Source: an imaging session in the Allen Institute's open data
# Somatostatin cells that disagree about disagreement

A patch of dots moves one way while the scene around it moves another. In the primary visual cortex (V1) of this mouse, one somatostatin-expressing inhibitory neuron responded strongly to that conflict and hardly at all to uniform motion. Another, 25 micrometres away, responded to uniform motion and lost nearly half its response under conflict. Of 22 such cells in V1, six favoured conflict and six favoured agreement. The conflict cells also had a blind spot: they were nearly silent whenever the background moved in one particular direction.

Somatostatin (Sst) cells are often pictured as one pool that measures how large and uniform a stimulus is and inhibits the cortex in proportion. Here, under one genetic label, cells variously favoured an isolated object, a motion contrast, a uniform flow or a disordered one. All measurements come from one session in one animal. Published work is attributed, and the mechanisms are proposals.

## The circuit and the experiment

Sst cells in the upper cortical layers inhibit the dendrites of pyramidal cells. They receive little direct drive from the thalamus and instead pool the output of surrounding pyramidal cells, through synapses that strengthen with sustained firing (reviewed by Yavorska and Wehr, 2016). Interneurons that express vasoactive intestinal peptide (VIP) inhibit them in turn. Sst responses can grow with stimulus size, which made these cells a likely source of surround suppression, the weakening of a neuron's response when a stimulus spreads beyond its receptive field (Adesnik and colleagues, 2012).

A 16-week-old male mouse, free to run on a disc, watched a screen for 69 minutes with no task. Two-photon imaging followed the calcium indicator GCaMP6f in Sst cells, 108 to 248 micrometres deep, in four areas at once. There were 81 distinct active cells: 22 in V1, and 22, 27 and 10 in the anteromedial (AM), anterolateral (AL) and rostrolateral (RL) higher visual areas.

After receptive-field mapping, gratings and blank screens, the mouse saw 2,024 one-second displays of bright moving dots, separated by half a second of darkness. The dots filled a lone central patch roughly 25 degrees wide, or the full field, or a patch and a background that moved in different directions. Either all, 60% or none of the dots shared a direction, a quantity called coherence. The mouse ran on about a third of trials, mostly early on.

A response below is the percentage rise in fluorescence from just before the dots appeared to the last 0.6 seconds of the display, usually on trials that followed a screen-filling display. Bands and error bars in the figures are standard errors across trials.

## Cells that look at the patch prefer it alone

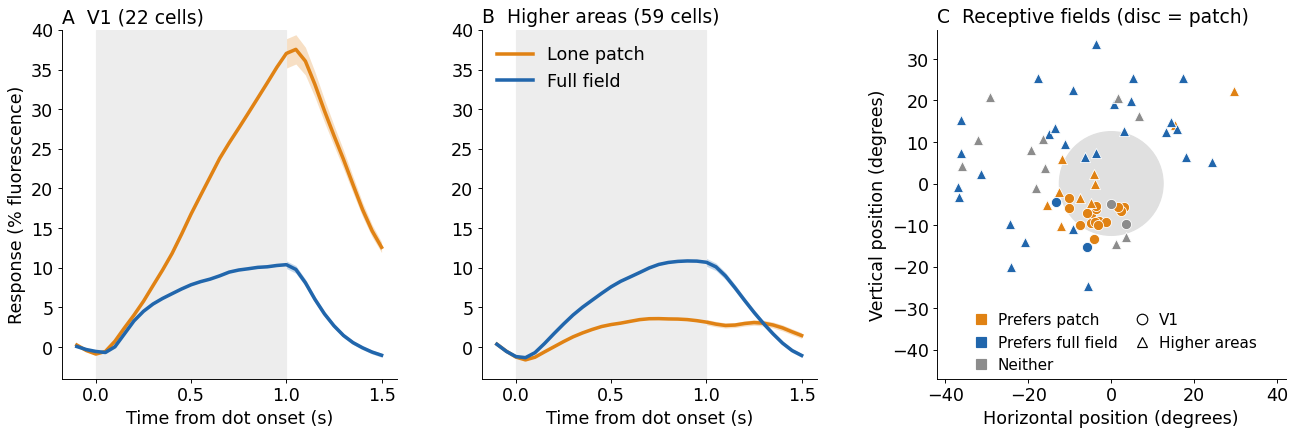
V1 Sst cells responded more to a few dots than to a screenful, chiefly when the mouse ran. Over the whole session their mean response was 25% to the lone patch and 9% to the full field, a ratio of 2.8 (95% interval 2.2 to 3.4). Seventeen of the 22 preferred the patch and three the full field. Their activity climbed for the whole second, reaching half its final height only after 0.53 seconds, against 0.31 seconds in patch-preferring cells of the higher areas. Synapses that strengthen with use could produce such a ramp, although the slow indicator must contribute.

The higher areas seemed to follow the opposite rule, with 35 of 59 cells preferring the full field and ten the patch. Much of that difference is geometry. The V1 receptive fields clustered on the lower part of the patch, whereas most of the others lay outside it. Across all areas, 18 of the 22 cells with fields centred inside the patch preferred it alone. Only two of the 25 cells with fields more than 20 degrees from its centre did so.

This agrees with the finding that Sst cells show surround suppression themselves when a stimulus is well centred on them (Dipoppa and colleagues, 2018). They probably inherit it from the pyramidal cells that drive them. Size is not the whole explanation, however. Full-field gratings, seen mostly during running, drove the same V1 cells well, by 31%. The lone patch also left most of the screen dark, and the pupil widened by about a quarter during it, so this comparison mixes size with brightness. The next one does not.

## Two opposite rules for relative motion

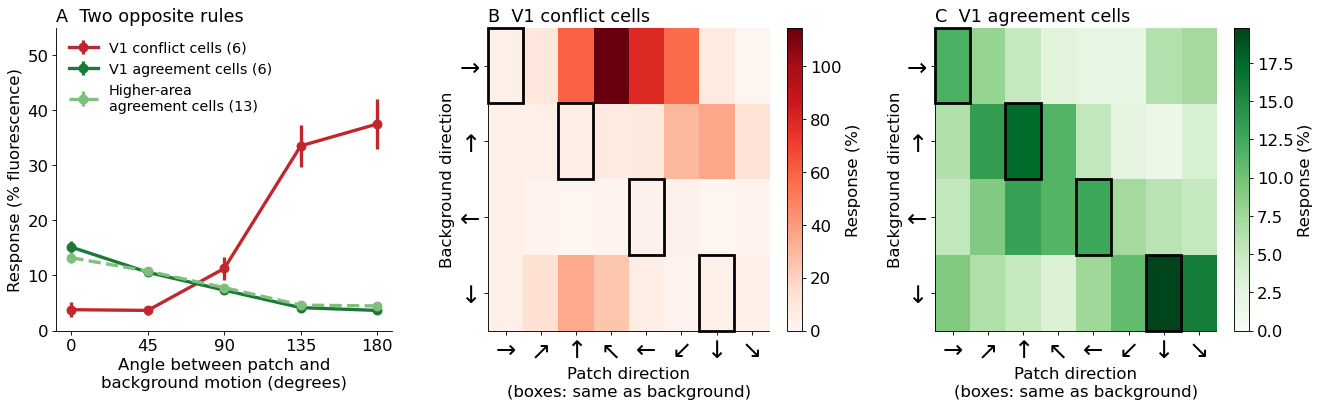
With dots covering the whole screen, 25 of the 81 cells were sensitive to the angle between patch and background motion, beyond the summed effects of the two directions themselves. No cell showed this when responses were shuffled against the stimuli.

Six of them, all in V1, were conflict cells. With fully coherent dots they responded by 4% to uniform motion, which had no patch border, and by 4%, 11%, 34% and 38% as the patch turned 45, 90, 135 and 180 degrees away from the background. The lone patch also gave 38% over the whole session, although it was weaker than opposed motion at rest and stronger during running. Individual cells varied widely, from 6% to 91% for opposed motion. The top value came from a very dim cell, whose percentages are inflated; the other five rose from 2% to 27%.

The other 19 were agreement cells. The six in V1 fell steadily from 15% for uniform motion to 4% for opposed motion, and the 13 in higher areas fell from 13% to about 4%. The V1 agreement cells responded just as well to the lone patch, by 17%, so on average a matching background added nothing and an opposing one suppressed them. In V1, both groups began to distinguish the displays about a quarter of a second after onset. Both effects weakened when the motion was noisier: at 60% coherence, conflict cells rose only from 7% to 14%.

The three strongest conflict cells and the V1 agreement cells respond to a relationship: neither adding nor multiplying fixed patch and background preferences explains their pattern. The agreement cells gave 17% and 20% when everything moved up or down, but 5% and 2% when patch and background moved vertically against each other. One conflict cell responded about five times as strongly to either vertical conflict as to uniform vertical motion, and two others each responded to just one of these conflicts. The three weaker conflict cells responded mainly on a single background, which fixed preferences and a firing threshold could largely explain.

The division was robust. All 15 cells with a clear effect in the first half of the session kept its sign in the second. It held whether the mouse ran or sat, and allowing for gaze and pupil size left it unchanged. The surrounding tissue did brighten along with the conflict cells, but by only a sixth as much.

Agreement cells fit the known circuit. With gratings, a mismatched surround recruits VIP cells, which suppress Sst cells and so release pyramidal responses to the odd stimulus (Keller and colleagues, 2020). Conflict cells are the surprise. A plausible explanation is that they pool pyramidal cells which have just been released in this way, and return inhibition to them. Their trial-to-trial fluctuations during these displays suggest a shared input: the correlation averaged 0.30 between two conflict cells, 0.12 between two V1 agreement cells and 0.04 across the groups.

The groups need not be distinct cell types. Conflict cells had receptive fields 6 to 11 degrees from the patch centre, against 5 to 14 degrees for V1 agreement cells, so small differences in position relative to the border could matter. Their absence from higher areas is also weak evidence, because only six cells there had fields centred inside the patch.

## Conflict counts most against one background

The conflict cells were far from even-handed, as the middle panel above shows. When patch and background differed by at least 135 degrees, they responded by 85% if the background moved rightward, by 24% and 25% if it moved up or down, and by only 2% if it moved leftward. Five of the six clearly responded most with the rightward background, and the sixth about equally with rightward and downward.

Neither component explains this alone. Uniform rightward motion evoked only 4%. Lone patches moving right and left evoked similar responses, 23% and 28%. The asymmetry appeared only in the combination, and it persisted when the mouse was still, at 65% against 1%. Agreement cells had no comparable gap and preferred matching to opposed motion on all four backgrounds.

On the standard layout of this apparatus, rightward on the screen is front to back for the mouse, the way the world flows during forward travel. These cells would then respond best to something moving against the flow of self-motion. That function is a guess, based on six neighbouring cells at one place in the visual field. A front-to-back bias is known in the same circuit, however: VIP cells and upper-layer pyramidal cells favour that direction for low-contrast gratings (Millman and colleagues, 2020). Direction-biased input from the surround could decide which backgrounds let the patch through.

## Running and disorder recruit different responses

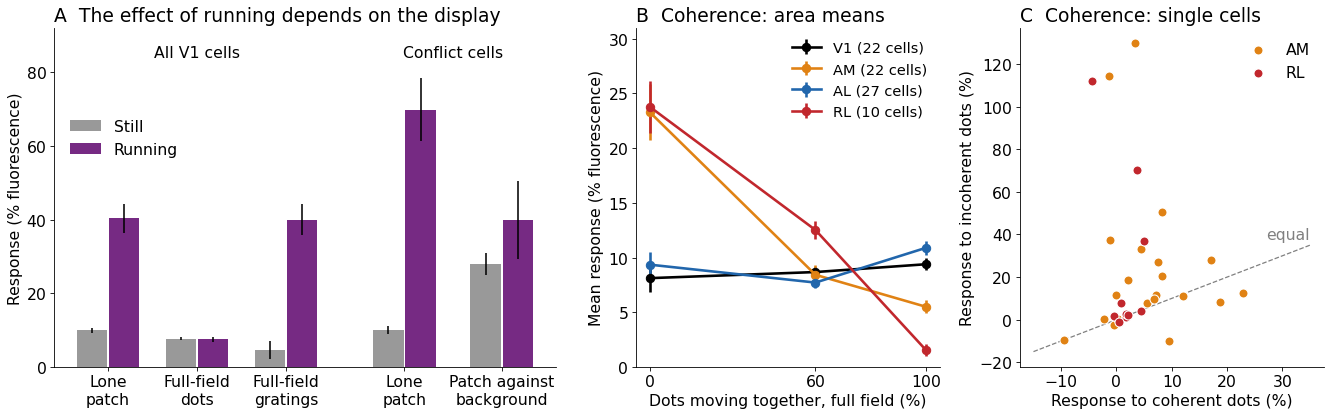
Running did not simply turn up V1 Sst cells. After the first 15 minutes of dots, when bouts of running and rest alternated, running raised the response to the lone patch from 10% to 40%, a fourfold gain (95% interval 2.8 to 5.8). The response to full-field dots stayed at 8% in both states. On a blank grey screen, running changed V1 fluorescence by less than 1%. The strong preference for the lone patch was therefore mostly a property of the active animal. Patch-preferring cells in higher areas also gained fourfold, although there the full-field response rose too, by about two thirds.

The conflict cells show how selective this was. Running raised their response to the lone patch from 10% to about 70%. Their response to a patch opposing its background went only from 28% to 39%, a change too small to be sure of, although with the rightward background it nearly doubled over the session as a whole. Two of them responded strongly to motion contrast at rest while largely ignoring an isolated patch. This also argues against the resting mouse simply looking away.

Arousal probably carries part of the effect. In the still mouse, V1 responses to the patch were 16% on the third of trials with the widest pupil and 7% otherwise. At similar pupil sizes, running still gave 41% against 22%. Earlier work found that running boosted Sst responses to 60-degree gratings but not to 5-degree ones (Dipoppa and colleagues, 2018). Full-field gratings here agreed, evoking 40% during running and 5% on the 13 trials at rest. The boost was thus missing for full-field dots in particular, so size alone does not set the gain. One possibility is that arousal amplifies local pyramidal drive, while a screenful of dots, unlike a grating, recruits enough suppression to cancel the increase.

In AM and RL, a different variable stood out: a large minority of Sst cells responded best to dots with no common direction. As full-field coherence rose from zero to 60% to 100%, the mean response fell from 23% to 9% to 6% in AM, and from 24% to 12% to 2% in RL. Fourteen of the 32 cells in these two areas declined with coherence and three increased. All 14 responded more to incoherent dots than to their best coherent direction. AL leaned the other way, with 11 cells increasing and three declining, and V1 was divided, nine against seven.

The preference held during both running and rest and in both halves of the session. Four cells, two in each area, dominate the averages, falling from 107% to nothing. The median AM cell fell only from about 12% to 5%, and the median RL cell from 3% to 2%. All nine declining AM cells lay at the shallower depth, 128 micrometres, where 16 of that area's 22 cells were found. Incoherent dots may also flicker more, so these cells need not be measuring disorder as such.

The preference is unexpected because AM as a whole is especially responsive to coherent motion (Sit and Goard, 2020), although that study found the strongest responses in the lower visual field and these AM cells mostly looked above the screen's centre. The two results could be connected. An Sst cell that pools inputs tuned to every direction may be driven best when all directions are present at once. Its inhibition would then lift as the motion became orderly, sharpening the pyramidal cells' preference for coherence. Pyramidal cells were not recorded here, so this remains a hypothesis.

## The previous second leaves a trace

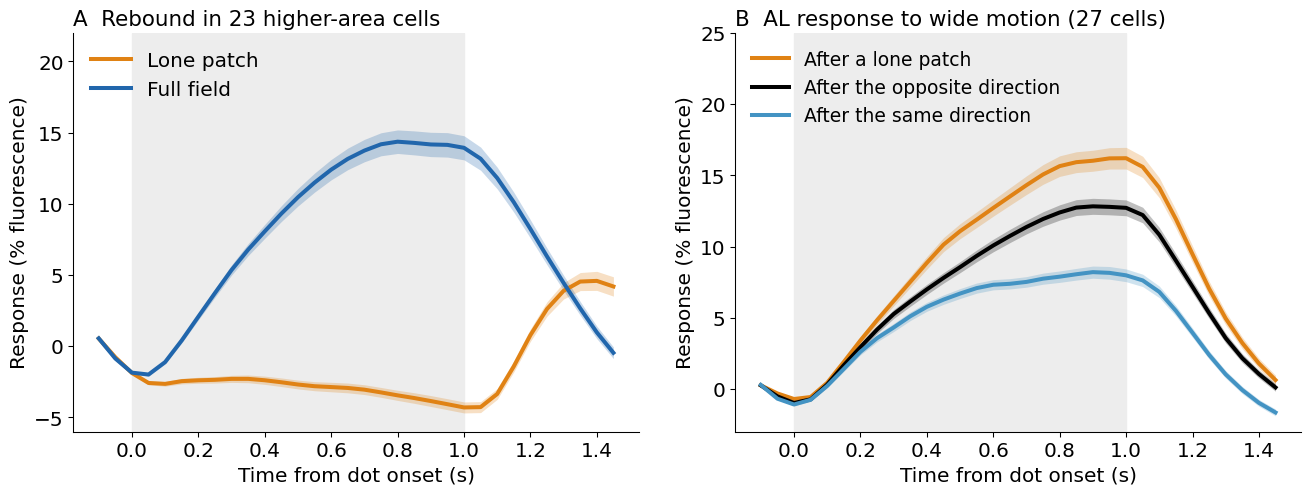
Twenty-four cells, 23 of them in higher areas, became active when the lone patch vanished. The rise began about 0.1 seconds after the dots disappeared and peaked at about 0.4 seconds. It averaged 15% during running and 4% at rest. Like other higher-area cells, these mostly looked beside the patch, with receptive fields a median of 20 degrees from its centre, and 17 of them preferred the full field. Only two cells rose after the full field ended, though a decaying response could hide a small rebound. The patch may suppress the flanking cortex, which rebounds on release, or the cells may simply respond to the dots going dark. The small dip during the patch cannot decide this, because calcium from the previous display was still fading.

The previous display also changed the next response. AL cells responded to wide motion by 7.4% when the preceding display had moved the same way, 9.2% when it had moved at right angles and 10.8% when it had moved the opposite way. Repetition thus cost about 30% relative to reversal, from nearly identical starting fluorescence. The effect was weaker in AM, marginal in V1 and undetectable in RL. In AL it remained after allowing for how strongly each cell had just responded, so it probably arises in direction-tuned inputs or their synapses rather than from fatigue of the Sst cell.

After a lone patch, which gave the periphery two seconds of darkness, the AL response was larger still, at 13.6%. Across the higher areas, about a quarter of this boost remained one trial later. Recovery from adaptation is a likely cause, but the pupil was also 38% wider after a lone patch, so some of the effect may begin in the eye.

## Sparse activity, durable preferences

These cells were quiet without a stimulus, although steady slow firing would go unseen. During two minutes of grey screen, 50 of the 81 produced no large calcium transient. The median cell produced 4.6 per minute during the dots and about 15 per minute during gratings. A typical transient raised fluorescence by 46% and lasted 0.7 seconds at half height, and probably reflects a burst of spikes.

The median cell rose clearly above noise on only 8% of dot trials. For conflict cells, much of that sparseness was selectivity. Four of the six responded on 64% to 94% of trials with a patch opposing the rightward background, and none responded on more than 4% of trials with uniform coherent motion.

Direction preferences changed little over 50 minutes. Fifty-three cells were tuned to the direction of full-field motion, although none was individually tuned to the direction of the lone patch. Of those 53, 44 kept the same best direction out of four between the two halves of the session, compared with 48 between interleaved sets of trials. Response size drifted more: the V1 response to the patch during running fell from 54% in the first quarter to 40% in the last. Habituation, declining arousal and a 17% fading of the cells' resting brightness could each contribute.

The resulting picture is of inhibitory cells with stable and quite specific preferences, whose strength depends on the animal's state and on what it has just seen. When an object moves against its background, some Sst cells in V1 fall quiet while their neighbours become active. Whether the two groups inhibit different pyramidal cells will determine what that exchange does for vision.

